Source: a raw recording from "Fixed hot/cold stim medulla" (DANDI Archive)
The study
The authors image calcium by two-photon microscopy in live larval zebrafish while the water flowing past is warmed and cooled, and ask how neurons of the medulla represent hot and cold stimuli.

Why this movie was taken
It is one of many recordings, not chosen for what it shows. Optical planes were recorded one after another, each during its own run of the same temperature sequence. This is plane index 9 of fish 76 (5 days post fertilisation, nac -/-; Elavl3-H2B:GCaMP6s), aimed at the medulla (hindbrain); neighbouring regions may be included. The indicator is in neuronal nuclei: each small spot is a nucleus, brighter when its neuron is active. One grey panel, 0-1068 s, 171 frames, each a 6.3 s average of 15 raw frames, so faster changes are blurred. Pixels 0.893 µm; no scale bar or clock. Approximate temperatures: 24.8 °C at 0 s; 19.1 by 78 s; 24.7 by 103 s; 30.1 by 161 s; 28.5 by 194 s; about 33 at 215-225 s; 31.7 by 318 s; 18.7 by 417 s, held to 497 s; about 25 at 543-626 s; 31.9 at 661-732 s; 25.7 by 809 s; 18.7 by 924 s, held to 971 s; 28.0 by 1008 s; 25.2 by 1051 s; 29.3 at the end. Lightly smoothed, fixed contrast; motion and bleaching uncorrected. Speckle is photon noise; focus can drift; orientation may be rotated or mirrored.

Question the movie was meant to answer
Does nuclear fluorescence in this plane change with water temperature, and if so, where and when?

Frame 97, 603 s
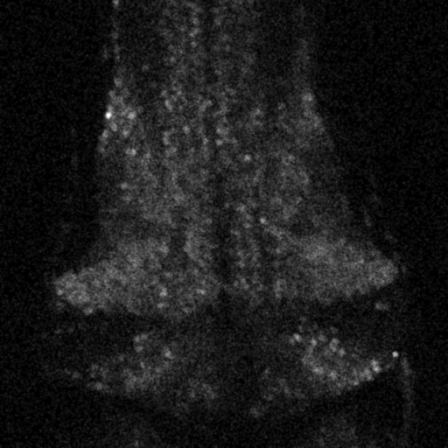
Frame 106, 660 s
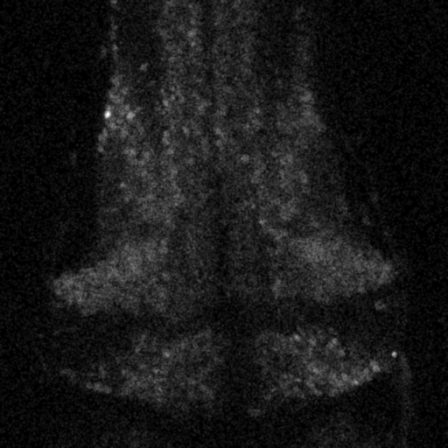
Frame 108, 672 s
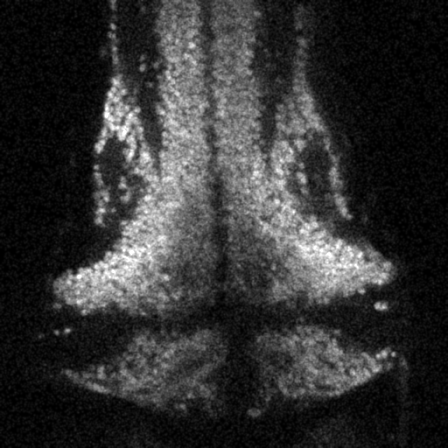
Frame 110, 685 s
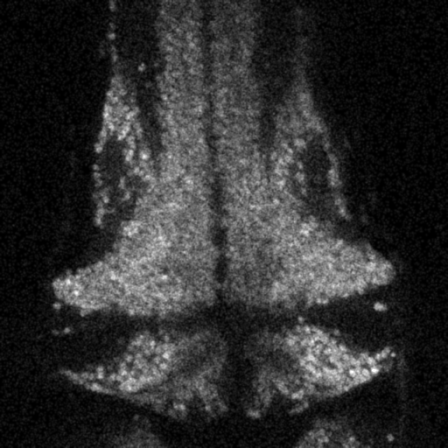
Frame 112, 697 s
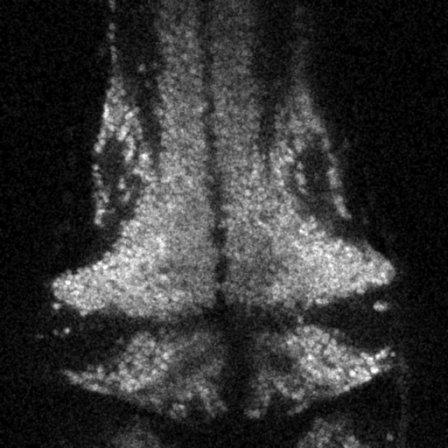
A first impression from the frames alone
Second surge travels as a slow caudal-to-rostral front with decline behind it. Seen: at 666 s caudal columns and caudolateral groups are bright while the rostral medulla is still dim. At 672 s the wings are bright, by 678-685 s the cerebellum and tectal edge follow, and the caudal columns are already dimming. Inference from the notes' distances: roughly 25-40 µm/s, far slower than synaptic or axonal conduction and near published spreading-depolarization speeds. The speed rests on only a few frames.

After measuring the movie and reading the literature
Slow tail-to-head wave in a warmed fish hindbrain
In one of four heat-related surges seen in a single zebrafish larva, brightening of nearly all hindbrain nuclei spread from the tail end towards the head at about 25 µm/s; the other three surges did not travel that way, and one movie from each of four other larvae warmed to similar temperatures showed no such surge.

What speaks against a general claim comes first. Only one of four surges, in one fish, travels slowly from tail to head. Mechanism could not be tested: there is no voltage, potassium, oxygen or circulation signal, and raw 0.42 s frames were not available.

That one front is real. With the water at 31.9 °C, cord-end nuclei light first and those nearer the head follow. The midline 50 % crossing moves from 664 to 674 s along the medulla, and the tectal edge follows at 681-683 s. Slope keeps its sign and rough size at four thresholds in four strips. The midline speed is about 24 µm/s, over roughly three averaged frames. Averaging did not create it: a simulated simultaneous onset gave no slope, and a simulated 25 µm/s front was recovered. A small focus or scatter change accompanies the surge, since neuropil gaps double and skin signal rises somewhat, but the right skin line is unchanged as the front passes.

The front is not one plane: the cerebellum rises before it arrives. The decline behind it is largely a shared dip at 685-691 s, deeper and one frame earlier caudally, followed by a second rise. Of the other three surges, the first in this plane is near-simultaneous along the midline, and both in plane 7 begin in the cerebellum.

The surges belong to this fish: 4 of 4 main heat steps in fish 76 against 0 of 8 in four others, one movie each and in other planes. In plane 7 the second surge begins about 50 s after the plateau is reached, which suggests a delayed threshold rather than sensation.

A spreading-depolarization-like wave in a compromised larva fits best, at about 60 %. Against it, the plateau outlasts the heat: fluorescence is still 3.5-4.7 times baseline at 18.7 °C and recovers only by 547 s. The fish was also twice baseline in the first cooling. Seizure-like recruitment, or general calcium failure crossing local thresholds in turn, remains possible. The fish's ill health is inferred.

The nearest paper I opened reports a hindbrain-first calcium wave after cardiac arrest in larvae (PMC5583756). A second attributes SD-like waves in heated larvae to Andreassen 2022, which could not be opened. What is left as new is repeated, reversible surges near 32 °C with a changing leading site, in one fish. The practical use is a caution against pooling fish 76 as a sensory responder. The record does not mention it, and no source paper was found.

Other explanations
1. Seizure-like recruitment of regions in sequence: about 20 %. For: cerebellum ahead of adjacent medulla, leading site changes, dip and second rise. Against: graded front within continuous tissue, long plateau with no repeated bursts at 6.3 s resolution. Needs raw frames; untested.
2. General calcium dysregulation or pump failure in a dying fish without a self-propagating wave, with local thresholds crossed in turn: about 12 %. For: brightening in cold too, plateau outlasting the heat. Against: steep onset (two-frame log rise 1.15-1.43) and an ordered 24 µm/s sequence at constant 31.9 °C.
3. Focus change or tilt: about 4 %. For: outline changes, drift, skin signal rises by 30-40 % and neuropil gaps double. Against: 72-90 % of tissue pixels more than double, right skin line unchanged while the front passes, surge repeats in a second plane. No z-stack was available to settle this.
4. Sensory coding of heat: about 2 %. Against: 0 of 4 other fish, near-universal recruitment, delayed onset.
5. Direct temperature effect on indicator or laser: about 1 %; temperature was constant at 31.9 °C. It may contribute to the slower cold brightening, which other fish show too (1.2-2.0 times).
6. Frame averaging: about 1 %. Simulated simultaneous onset gives no slope.

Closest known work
PMC5583756 (opened, passages) is the nearest paper I opened: in HuC:GCaMP5 larvae a calcium wave starts in hindbrain after cardiac arrest and moves to midbrain and telencephalon. Same: panneuronal, hindbrain-first. Differs: cardiac arrest, about 1800 s latency, calcium overload and neuronal death; here warming, reversible, repeated.
PMC11790490 (opened, passages): slow calcium waves after electrical stunning; it describes the wave above as caudal-rostral and says SD-like brain-wide waves occur with heat-induced neural dysfunction in larvae, citing Andreassen 2022.
PMC9522358 (Andreassen 2022; could not be opened): known only through; probably closer than any paper I opened.
PMC12308358 (opened, passages): neural failure at the thermal limit in trout; no wave.
PMC2137934 (opened, passages): heat-induced SD-like surges in locust; 1.9-2.4 mm/min in propagation tests.
Left as possibly new: repeated, reversible surges near 32 °C in one larva, with a leading site that differs between episodes.

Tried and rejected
Background, saturation and drift do not explain the front; skin and neuropil landmarks are not fully stable across the surge, so a small focus or scatter change remains. Simulated simultaneous onset gave no slope. Thresholds of 10-75 % and four separate strips all kept the main second-surge front, but gave mixed signs in the other three surges. A count of swim-like transients mixed surge edges with real events and is not used. A brief, patchy 970-985 s event in fish 71 is not counted as a repeat. A planar whole-field fit was replaced by strips because the cerebellum breaks the front. Fish 90 has 29 % of tissue pixels above 2-fold in the first hot period, but its mean is 1.01-fold, with fastest two-frame rise 0.33 at the second step; motion was not excluded there.

